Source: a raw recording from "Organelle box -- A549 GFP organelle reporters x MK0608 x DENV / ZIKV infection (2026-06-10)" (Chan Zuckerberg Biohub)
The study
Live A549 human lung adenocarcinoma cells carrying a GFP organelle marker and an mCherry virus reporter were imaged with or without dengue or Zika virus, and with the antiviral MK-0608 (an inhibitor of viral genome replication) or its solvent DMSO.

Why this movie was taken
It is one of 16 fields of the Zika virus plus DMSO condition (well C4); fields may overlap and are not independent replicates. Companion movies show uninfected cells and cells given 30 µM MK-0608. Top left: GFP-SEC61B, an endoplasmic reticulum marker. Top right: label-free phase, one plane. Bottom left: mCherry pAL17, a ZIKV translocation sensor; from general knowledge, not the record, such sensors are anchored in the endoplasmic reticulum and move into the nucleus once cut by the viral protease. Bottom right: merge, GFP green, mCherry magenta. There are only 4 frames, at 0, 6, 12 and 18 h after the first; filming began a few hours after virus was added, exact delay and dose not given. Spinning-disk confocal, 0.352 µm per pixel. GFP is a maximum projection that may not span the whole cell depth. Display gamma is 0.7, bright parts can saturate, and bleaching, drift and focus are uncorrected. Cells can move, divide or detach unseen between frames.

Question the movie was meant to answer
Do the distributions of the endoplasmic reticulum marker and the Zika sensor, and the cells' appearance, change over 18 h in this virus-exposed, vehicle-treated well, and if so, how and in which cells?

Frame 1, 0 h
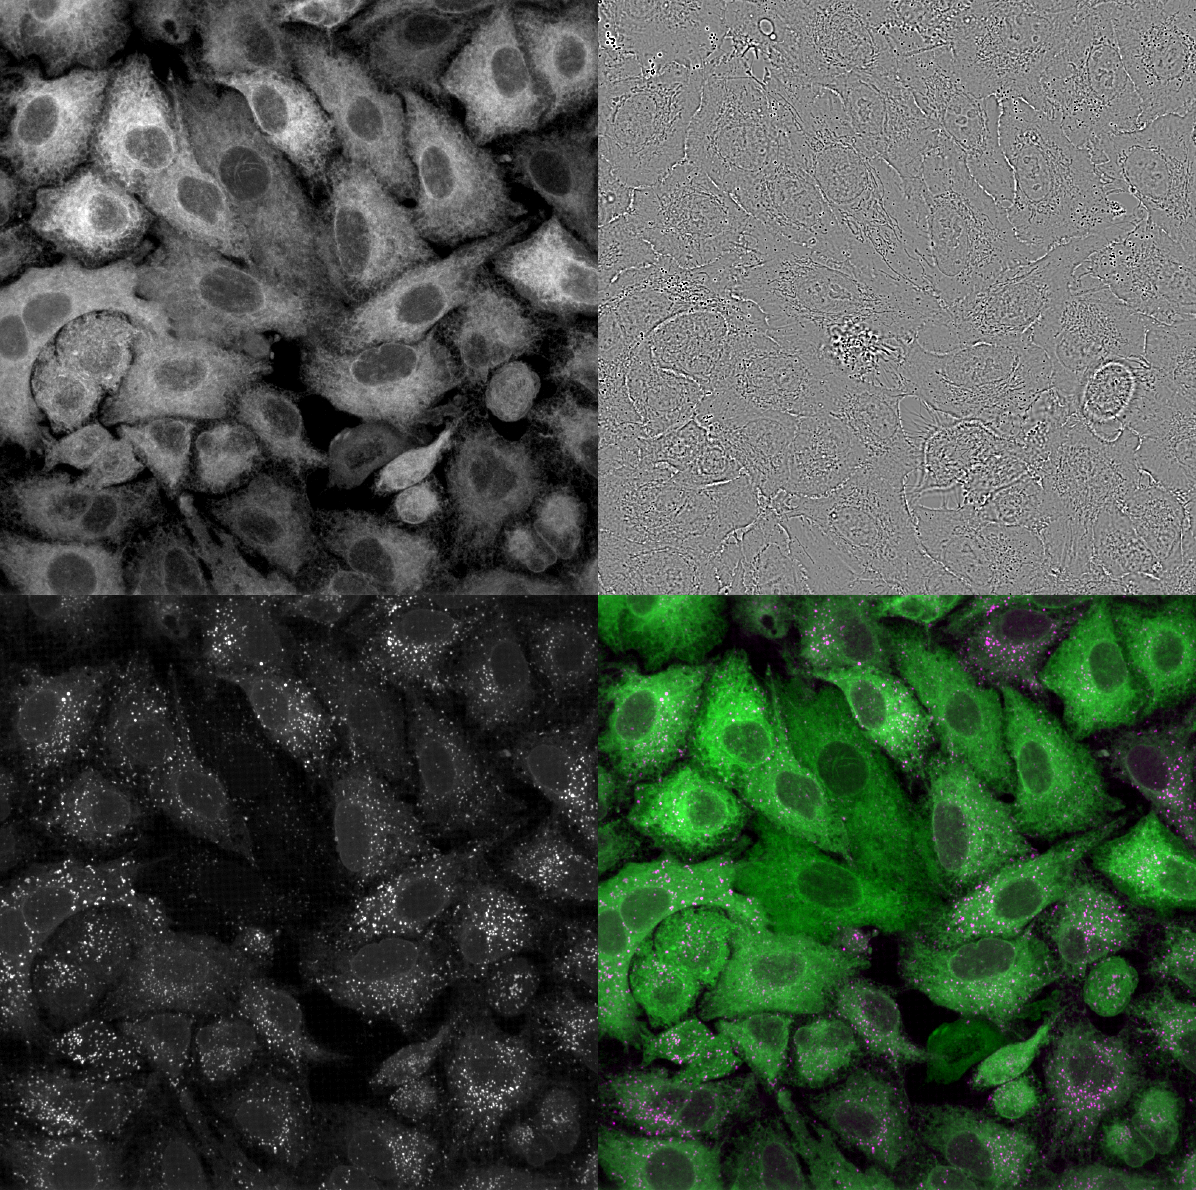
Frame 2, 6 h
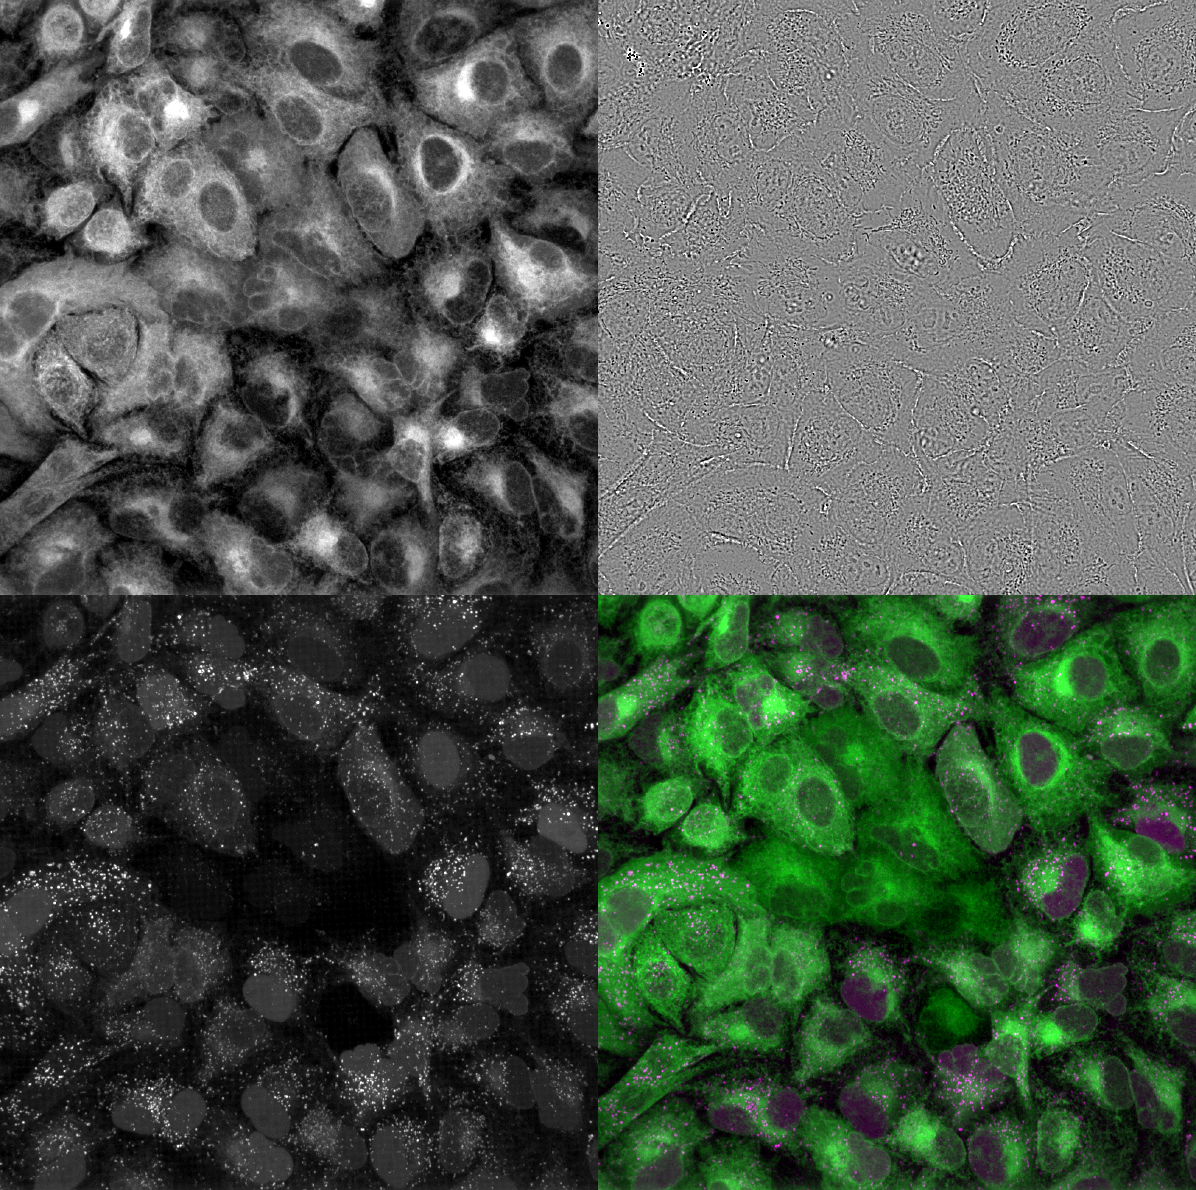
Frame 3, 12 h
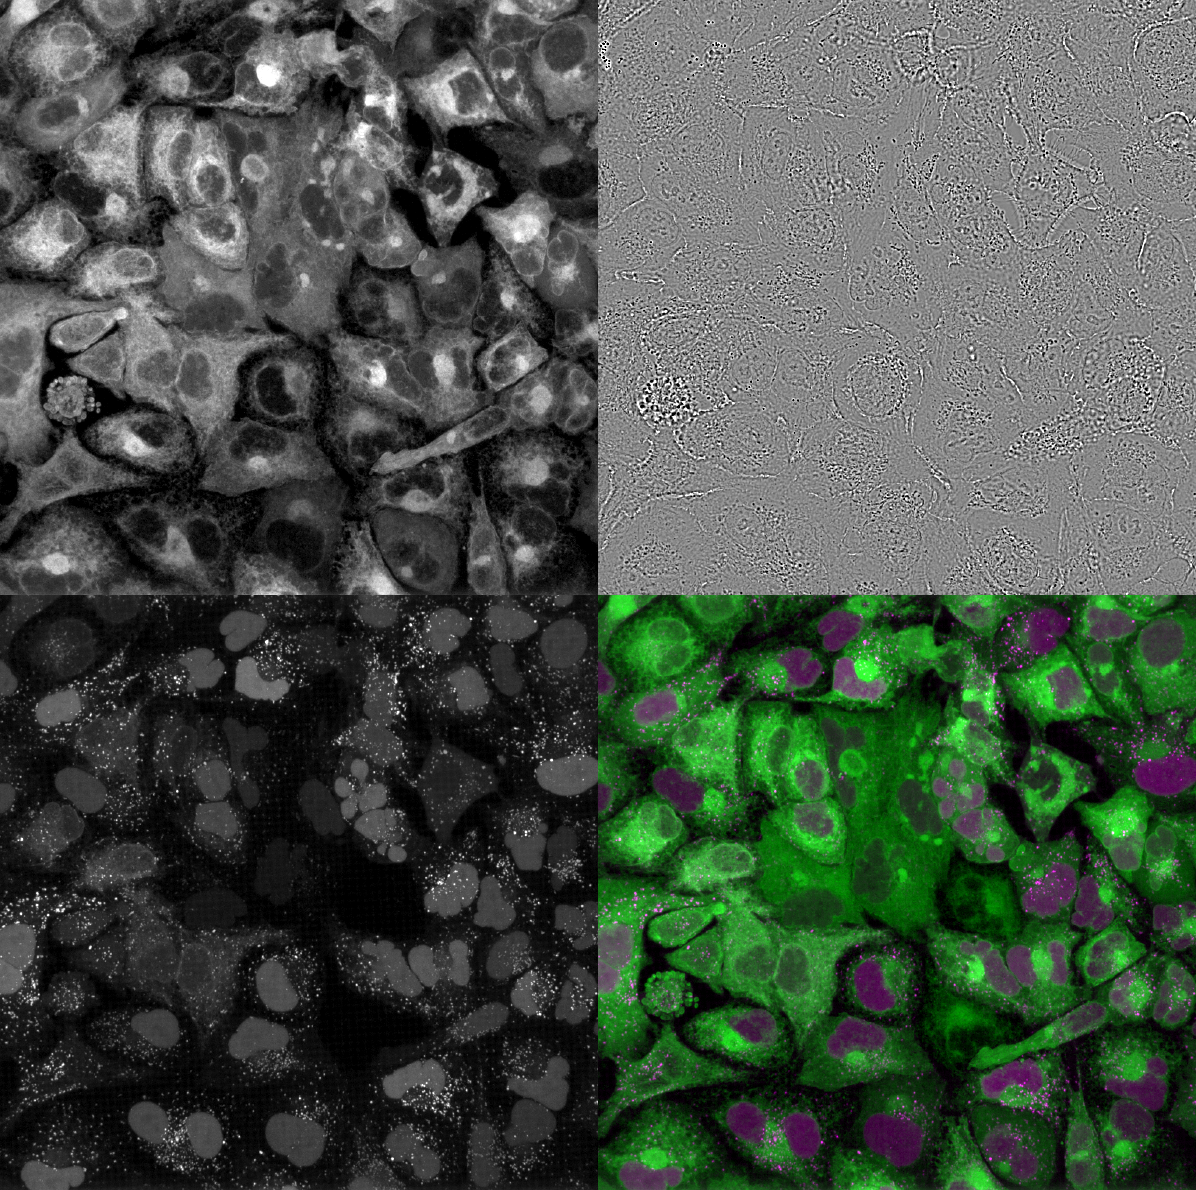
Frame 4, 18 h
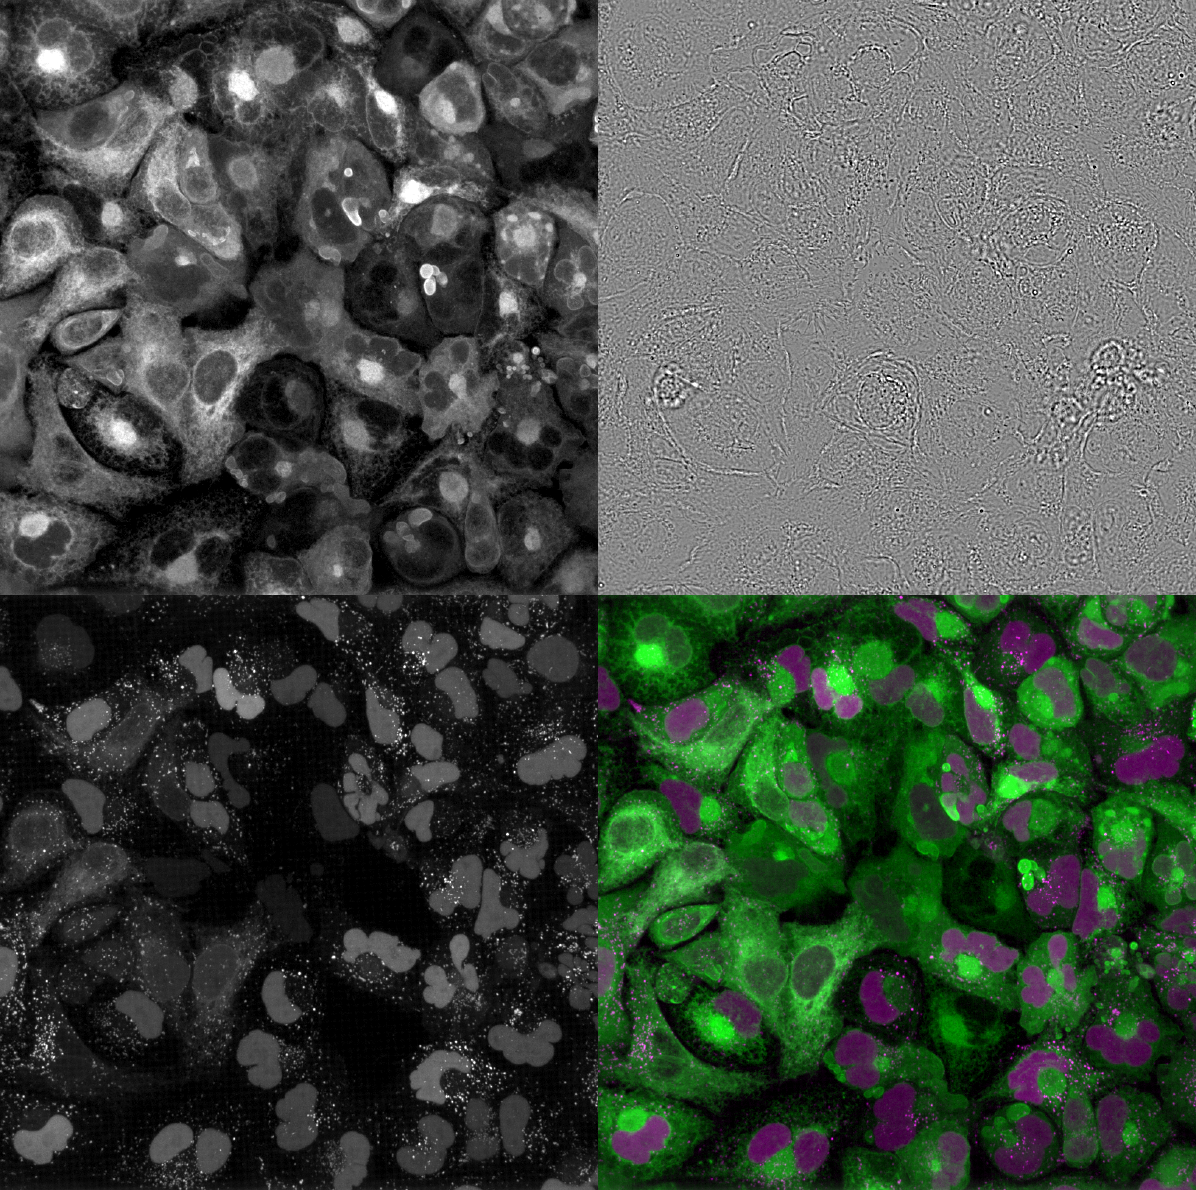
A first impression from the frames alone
A possible path from one interphase nucleus to a persistent micronucleated cell during infection. Seen: at about the same place, a cell has one oval nucleus at 0 h. At 6 h there is a sharply bordered, lens-shaped cell with sensor spread through most of it, a curved SEC61B streak and an indistinct nucleus. At 12 h there is a tight cluster of several small sensor-filled bodies, and at 18 h a similar cluster with very bright SEC61B globules among its lobes. Established: mitotic slippage or failed chromosome congression can make many micronuclei. Inference: if this is one cell, it may have entered mitosis, failed to divide and rebuilt many import-competent nuclei. That would be a different route to fragmentation from denting by an ER factory. The 6 h gaps mean identity and mitosis are both unproven.

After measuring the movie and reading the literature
Fragmented nucleus: failed division is not shown
At one spot in a Zika-exposed culture an oval nucleus, then a lens-shaped cell, then a cluster of nuclear pieces appear in turn, but our tests do not show that they are one cell or that it tried to divide, and one uninfected field shows a similar sequence.

The tests that would decide this come first, and none supports the proposed path. Lineage cannot be followed over 6 h gaps. There is no DNA channel. The substitutes for mitosis are negative or uninformative, and infected and uninfected rates were not obtained.

What is seen is one event in one field. An oval nucleus at 0 h, a smooth lens-shaped cell at 6 h with sensor throughout and an SEC61B streak, and sensor-filled nuclear pieces at 12 and 18 h lie at about the same place. Drift is small. Most pieces are sensor-filled and dark in SEC61B, so they are not made by display scaling. The maximum projection could, however, merge stacked cells and hide condensed chromosomes in the lens, and 6 h sampling could splice different cells into one story.

At 12 h the cluster touches a second group of nuclear bodies with its own SEC61B body. It looks like two cells, but only 2 of 3 profiles show a boundary, and a boundary between nuclear envelopes in one cell would look alike. I therefore do not claim either completed or failed division.

The lens first looked mitotic because its oval held less sensor than its cytoplasm (0.49-0.89). That does not hold up. The oval nucleus at 0 h already gave 0.93, and on one fixed geometry 0.85 against 0.76-0.85 for the lens. An uninfected interphase nucleus gave 0.63 or 1.08 depending on placement. The ER signal in the lens oval falls within the interphase range, far above a mitosis-like neighbour at 12 h, although two other mitosis-like cells also gave high medians.

In 1 of 2 uninfected fields a similar lens appears at 12 h, with a row of lobes nearby at 18 h. Both uninfected fields contain lobed or multiple nuclei. So the sequence cannot be assigned to infection. Infected fields add bright ER bodies and dented nuclei, and one infected cell shows a many-lobed nucleus against such a body, which keeps an interphase route open.

The record is silent. The nearest paper, PMC5180086, filmed micronuclei arising from faulty mitoses in Zika-infected neural progenitors; PMC9093132 found lobed nuclei and micronuclei there, less in non-neural lines. What is left as new is the possibility of that route in A549, which this case does not establish. I put faulty mitosis at 0.3, and the full infection-linked version at 0.13.

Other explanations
1. Mitosis of the lens cell with faulty exit, about 0.3 (division into abnormal daughters and slippage without division are not separable). For: smooth outline, even cytoplasm, separate import-competent bodies afterwards, mitosis-like neighbour. Against: no distinct condensed chromosomes in the lens; the sensor ratio matches the earlier interphase nucleus on one geometry.
2. Nuclear envelope leak or rupture in interphase, about 0.05. For: sensor throughout the cell. Against: sensor was spread before translocation in many cells; no direct mark of rupture.
3. Overlapping cells in projection as the full explanation of the lens, about 0.05. For: crowded layer, maximum projection, faint rim. Against: the lens edge is also seen in phase.
4. Drift, saturation or focus as source of the lobes: rejected, as most lobes appear as sensor-filled bodies and as SEC61B-dark areas; the 18 h globules do saturate.

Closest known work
Nearest: PMC5180086 (opened, passages). 10-minute H2B-mCherry imaging of ZIKV-infected neural progenitors shows lagging chromosomes, micronuclei and multipolar divisions, more than in mock. Same: the proposed route, directly filmed. Differs: cell type, no ER marker.
PMC9093132 (opened, passages): fixed ZIKV-infected neural progenitors with multilobed nuclei and micronuclei, each with an envelope, read as mitotic catastrophe and absent when mitosis was inhibited. Less frequent and severe in U-2 OS, Vero and HEK293; A549 not seen in the passages read.
PMC5303270 (opened, passages): multipolar spindles and extra centriolar foci in ZIKV-infected HeLa and other lines; fixed cells.
PMC10754076 (opened, passages): ZIKV ER clusters merge into perinuclear compartments; no nuclear fragmentation in the passages read.
PMC9640912 (opened, passages): live ER plus protease reporter moving into the nucleus in DENV infection; no mitosis in the passages read.
Left as new: only the unproven possibility of the same route in A549 with ER and sensor followed together.

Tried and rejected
Needed tests and outcomes. Lineage: not testable at 6 h spacing. Chromosome condensation: no DNA channel; the SEC61B substitute did not find it in the lens and misses some mitoses by its median. Loss of nuclear barrier by sensor ratio: came out uninformative. One or two cells at 12 h: 2 of 3 profiles with a boundary, ambiguous. Infected versus uninfected rate: not obtained.
Failed methods. Counting small sensor bodies and solidity in six movies: scored 1 clustered small body where the rosette is plain, and up to 9 in an uninfected frame. Watershed lobe counts mixed the two 12 h groups. Automatic nucleus detection from dark SEC61B blobs: 43 of 65 objects at 6 h had sensor ratio 0.8 or less, with a 5th percentile of 0.17, so gaps were probably included; it cannot serve as a nuclear reference, though it gives no support to the lens being unusual. Projected nuclear area cannot give DNA content. Matching the lower 12 h group to an 18 h nucleus: several candidates.

